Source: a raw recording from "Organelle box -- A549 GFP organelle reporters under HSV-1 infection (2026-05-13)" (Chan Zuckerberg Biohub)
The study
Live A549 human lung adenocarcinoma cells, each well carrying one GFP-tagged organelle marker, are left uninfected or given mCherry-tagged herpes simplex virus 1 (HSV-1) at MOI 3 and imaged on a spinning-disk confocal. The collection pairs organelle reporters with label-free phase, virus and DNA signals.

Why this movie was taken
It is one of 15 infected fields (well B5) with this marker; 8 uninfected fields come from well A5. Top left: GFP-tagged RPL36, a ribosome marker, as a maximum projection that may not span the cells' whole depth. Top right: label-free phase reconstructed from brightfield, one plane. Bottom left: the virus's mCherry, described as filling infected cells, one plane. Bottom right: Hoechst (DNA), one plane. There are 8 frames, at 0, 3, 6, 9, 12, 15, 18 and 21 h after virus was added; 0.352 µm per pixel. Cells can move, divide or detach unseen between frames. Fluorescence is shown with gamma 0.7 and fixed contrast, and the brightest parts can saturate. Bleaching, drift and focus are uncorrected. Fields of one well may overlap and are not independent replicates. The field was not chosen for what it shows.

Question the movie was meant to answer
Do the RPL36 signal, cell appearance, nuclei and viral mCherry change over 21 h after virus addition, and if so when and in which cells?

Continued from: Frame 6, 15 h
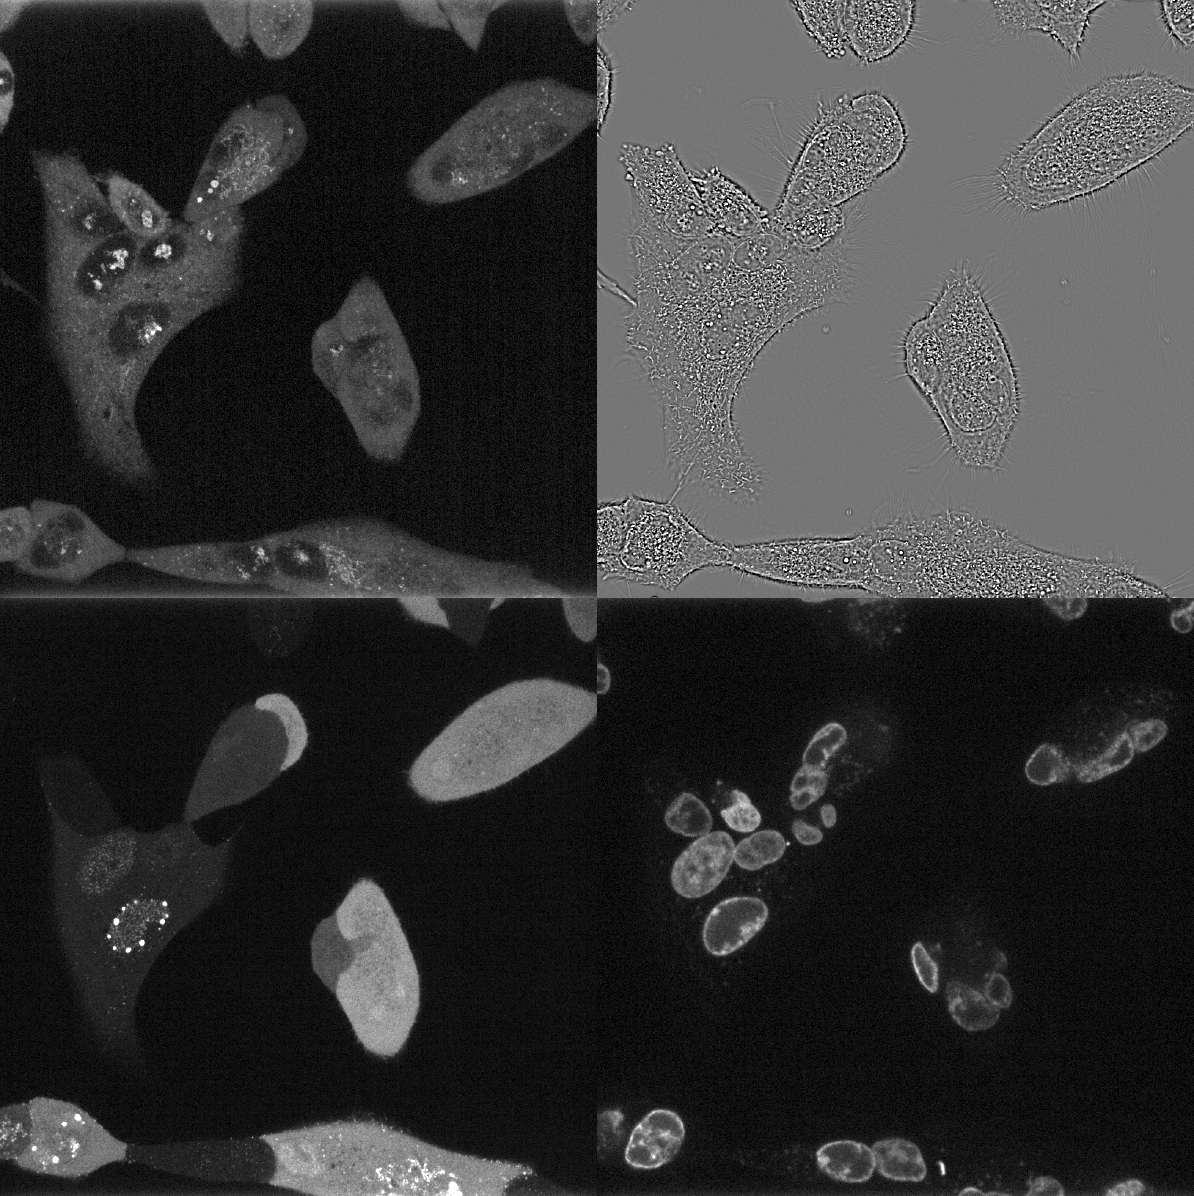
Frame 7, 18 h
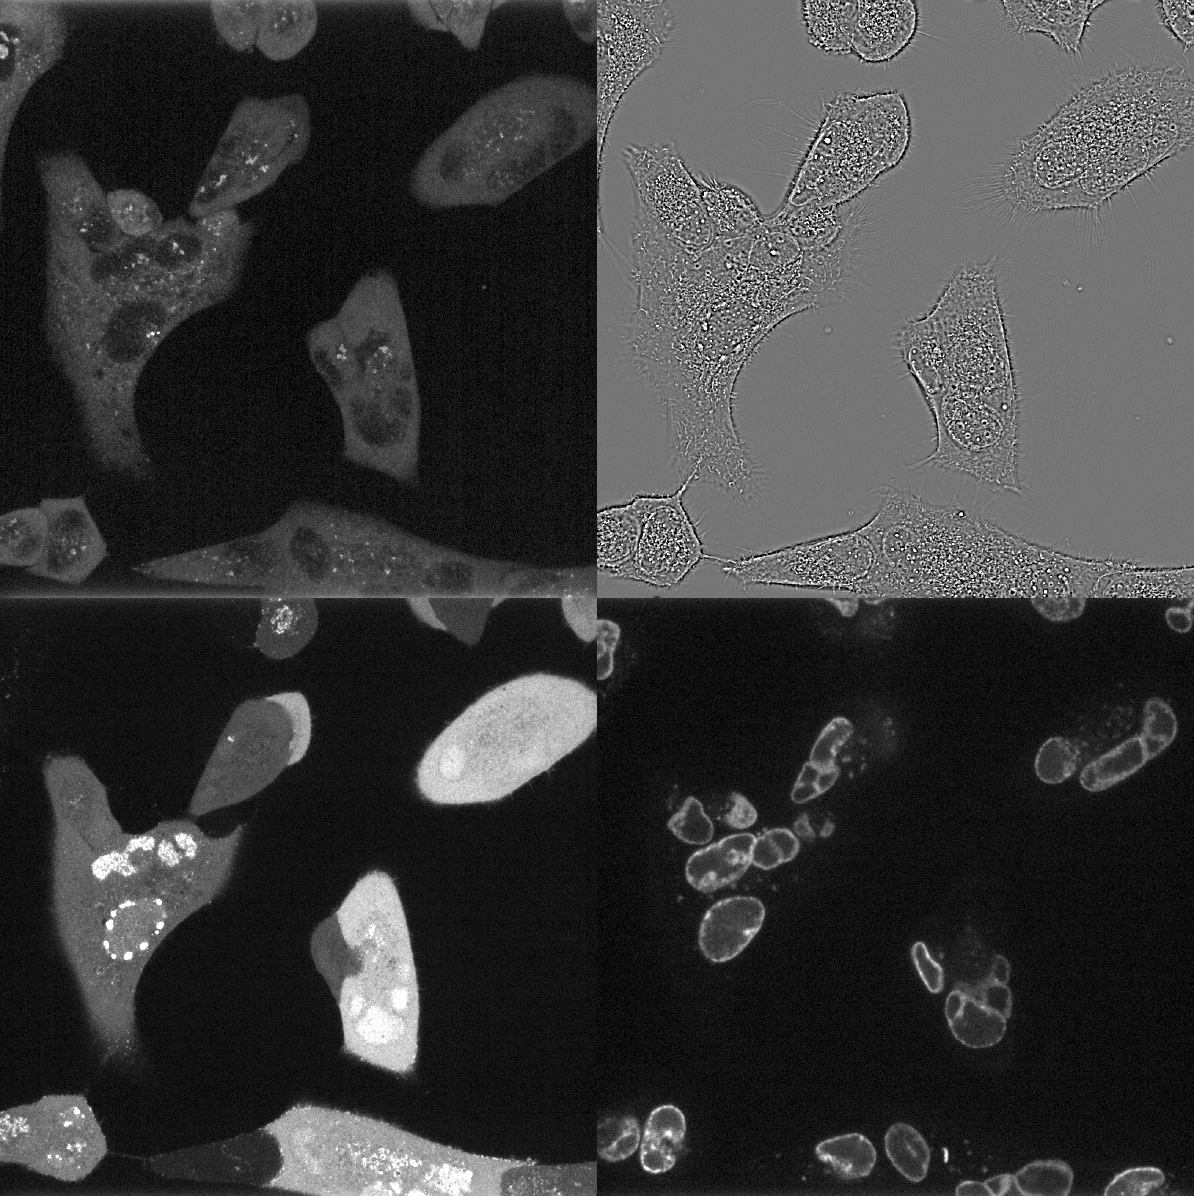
Infected nuclei are probably now turning over to virus production, with mCherry accumulating inside them as nucleolar RPL36 disappears. In the left-hand sheet, two nuclei that held large nucleoli at 15 h keep only specks, and dense mCherry occupies their Hoechst-poor lobes; trio nuclei show the same match. These lobes are probably viral replication or assembly compartments enriched in a tagged viral protein, although the tag's identity is not given; in other work, some fluorescent capsid-protein tags form nuclear aggregates [PMC3432071]. A neighbouring nucleus instead carries larger rim spots beside marginated chromatin, so nuclei in apparently shared cytoplasm are not synchronised. The upper-left arm nearly matches the sheet's mCherry but a thin boundary remains, so it is probably not part of that syncytium.

The lower-edge nucleus recently taken into the bright cell has lost its nucleolus, the mCherry-dim cell beside it keeps only specks, and the thread-like RPL36 is largely gone. A small cell against the sheet has rounded up and lost its compact nucleolus with mCherry barely above background, so nucleolar loss need not wait for visible expression. A cell at the upper-left edge shows the reverse: faint mCherry granules, yet bright nucleolar RPL36. Cytoplasmic RPL36 is dimmer; uninfected cells did not dim over these 3 h, so bleaching alone is unlikely, leaving reduced synthesis, loss or re-spreading.

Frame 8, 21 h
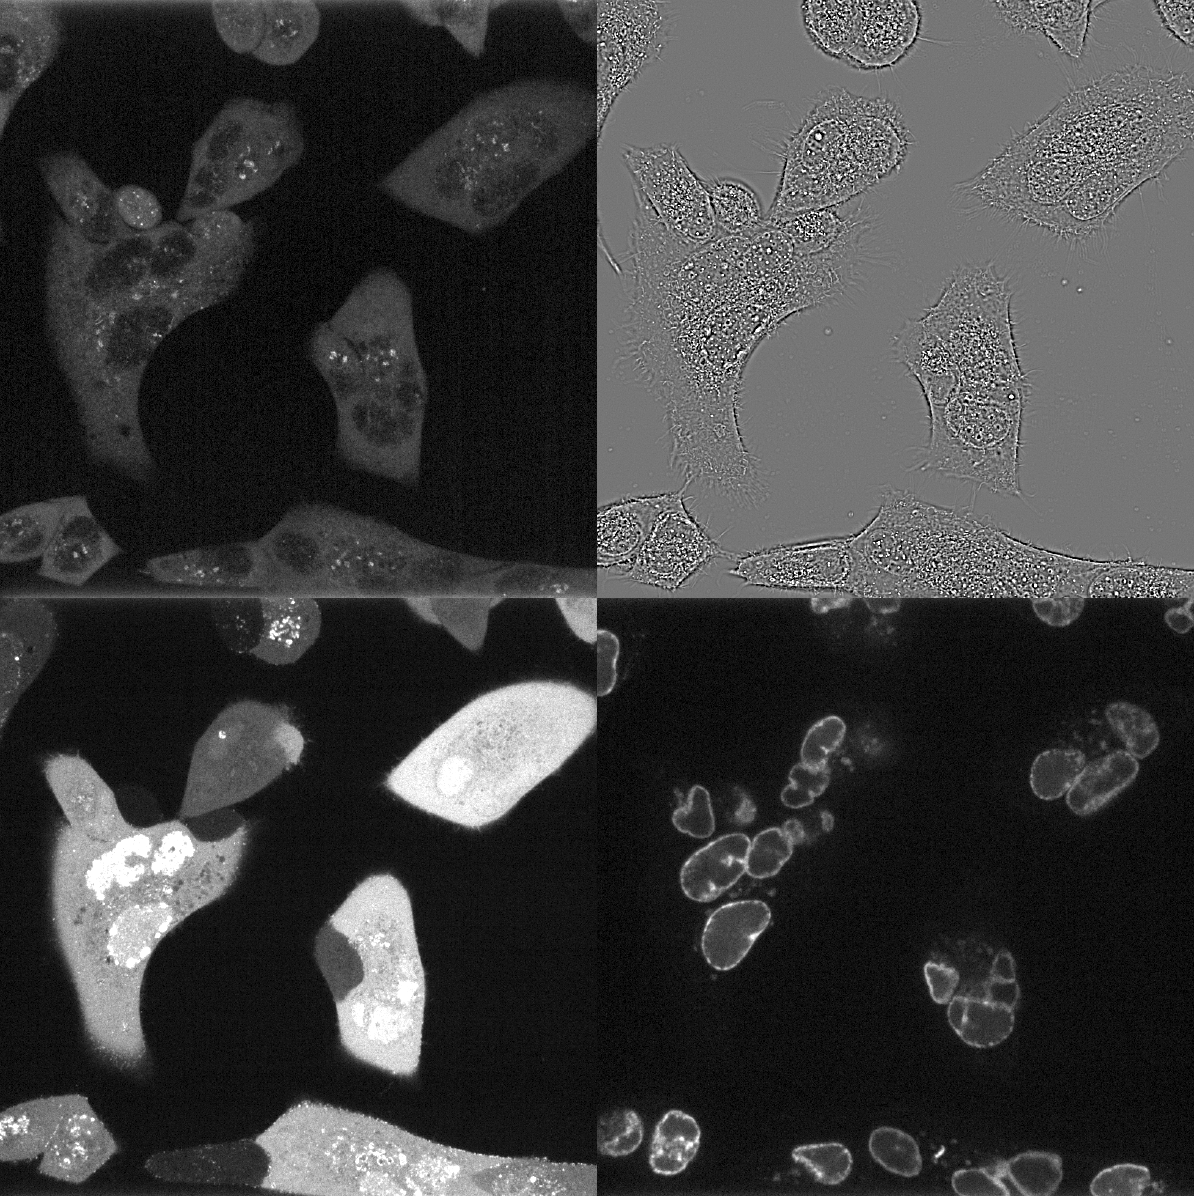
The infected cells are now deep in late viral expression, and latecomers are following the same course. The upper-left cell, which had only faint mCherry granules and a bright nucleolus at 18 h, now has mCherry throughout its cytoplasm and only small RPL36 specks, so nucleolar loss again accompanies expression, here within 3 h. The small rounded cell against the left-hand sheet, whose nucleolus was already lost, is now faintly mCherry-positive, so there nucleolar loss came before clear expression.

In the left-hand sheet, cytoplasmic mCherry rises strongly and its nuclear lobes enlarge towards saturation. The rim-spot nucleus is filling inward, with larger, partly merged spots, as expected if viral compartments are growing and coalescing. More mCherry puncta between these nuclei could be viral particles or protein aggregates. In the upper-right body, one hollow nucleus has a larger mCherry-filled interior while the other two lag, reinforcing asynchrony within apparently shared cytoplasm.

The dim cells beside the trio and at the lower edge keep sharp borders, so contact with strongly expressing neighbours has not led to fusion there. Cytoplasmic RPL36 persists, and the main infected cells remain attached without evident lysis, so pre-existing ribosomes probably still support viral translation.

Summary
Uninfected cells build ribosomes along a continuous route: RPL36 enters nucleoli, joins large-subunit particles and is exported to the cytoplasm. This route looked intact at 0–3 h and in nearly all cells at 6 h, although many had retracted by then. mCherry was barely detectable in one lower-edge cell at 6 h, clear by 9 h, and reached successive cells until 21 h. Nucleolar RPL36 faded around the same time in most of them, while a dimming cytoplasmic pool persisted. Host assembly therefore probably fails while existing ribosomes remain available for viral translation, although translation was not measured. In other work, HSV-1 sequesters ribosome-assembly factors and lowers subunit supply [PMC12204162].

From 6–9 h, and clearly by 15 h, nuclei became hollow with Hoechst at their rims. In several, mCherry spots or lobes filled the Hoechst-poor interiors (12–21 h), consistent with viral compartments displacing chromatin. Between 12 and 15 h, left-hand cells with compact nucleoli became a multinucleate sheet, the upper-right body probably fused, and the bright lower-edge cell probably took in a neighbour. Other neighbours kept sharp mCherry borders. The main infected cells remained attached at 21 h.

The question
Largely answered for this field. All four readouts change. Cells retract by 6 h, mostly before visible mCherry: cover fell from 59% to 50% of the field by 6 h and about 31% by 12 h. Two uninfected fields instead filled in to about 85% by 21 h and kept compact nucleoli in interphase cells, and their nuclei did not hollow, so imaging stress alone is an unlikely cause. Cytoplasmic RPL36 fell by about 37% over 21 h here, against 4–11% in those fields, so bleaching does not explain most of it. Another infected field showed the same sequence. Nucleolar loss follows cell by cell: in the trio by 9–12 h, the upper-right body at 12–15 h and the left-hand sheet by 18 h. The match with mCherry is imperfect: a mCherry-negative cell had mostly specks at 9 h, a small cell lost its nucleolus by 18 h with mCherry barely above background, and several positive cells kept nucleoli for a time. All infected fields share one well, so replicate wells, an earlier infection marker and full-depth imaging are still needed.

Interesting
1. mCherry does not simply fill cells. It marked nuclear rim spots at the lower edge at 12 h and in the left-hand sheet at 15 h, then saturated nuclear lobes at 21 h, so the tagged protein may enter replication or capsid-assembly sites, or aggregate, as some tagged capsid proteins do [PMC3432071]. Nuclear accumulation is clear; its identity is uncertain. Check the viral construct and co-stain ICP8, newly made viral DNA and capsids.

2. The left-hand sheet apparently fused while mCherry was still faint, yet its nuclei progressed differently. Its nuclei probably came from separate cells, at least one faintly positive at 12 h and others negative, so different infection times could explain this as well as each nucleus following its own viral genomes. Confidence is moderate, because membranes were not labelled. Test with a membrane dye, photoactivated cytoplasmic tracer and fusion-defective gB virus.

3. RPL36 briefly formed perinuclear threads, in the upper-right body at 12 h and the upper pair and lower edge at 15 h, around the time of nucleolar loss. Similar threads appeared in another infected field but not in the two uninfected ones. They could be ER-bound ribosomes or misassembled RPL36. The pattern is visible, but its meaning is a guess. Co-image ER, rRNA and another ribosomal protein at shorter intervals.

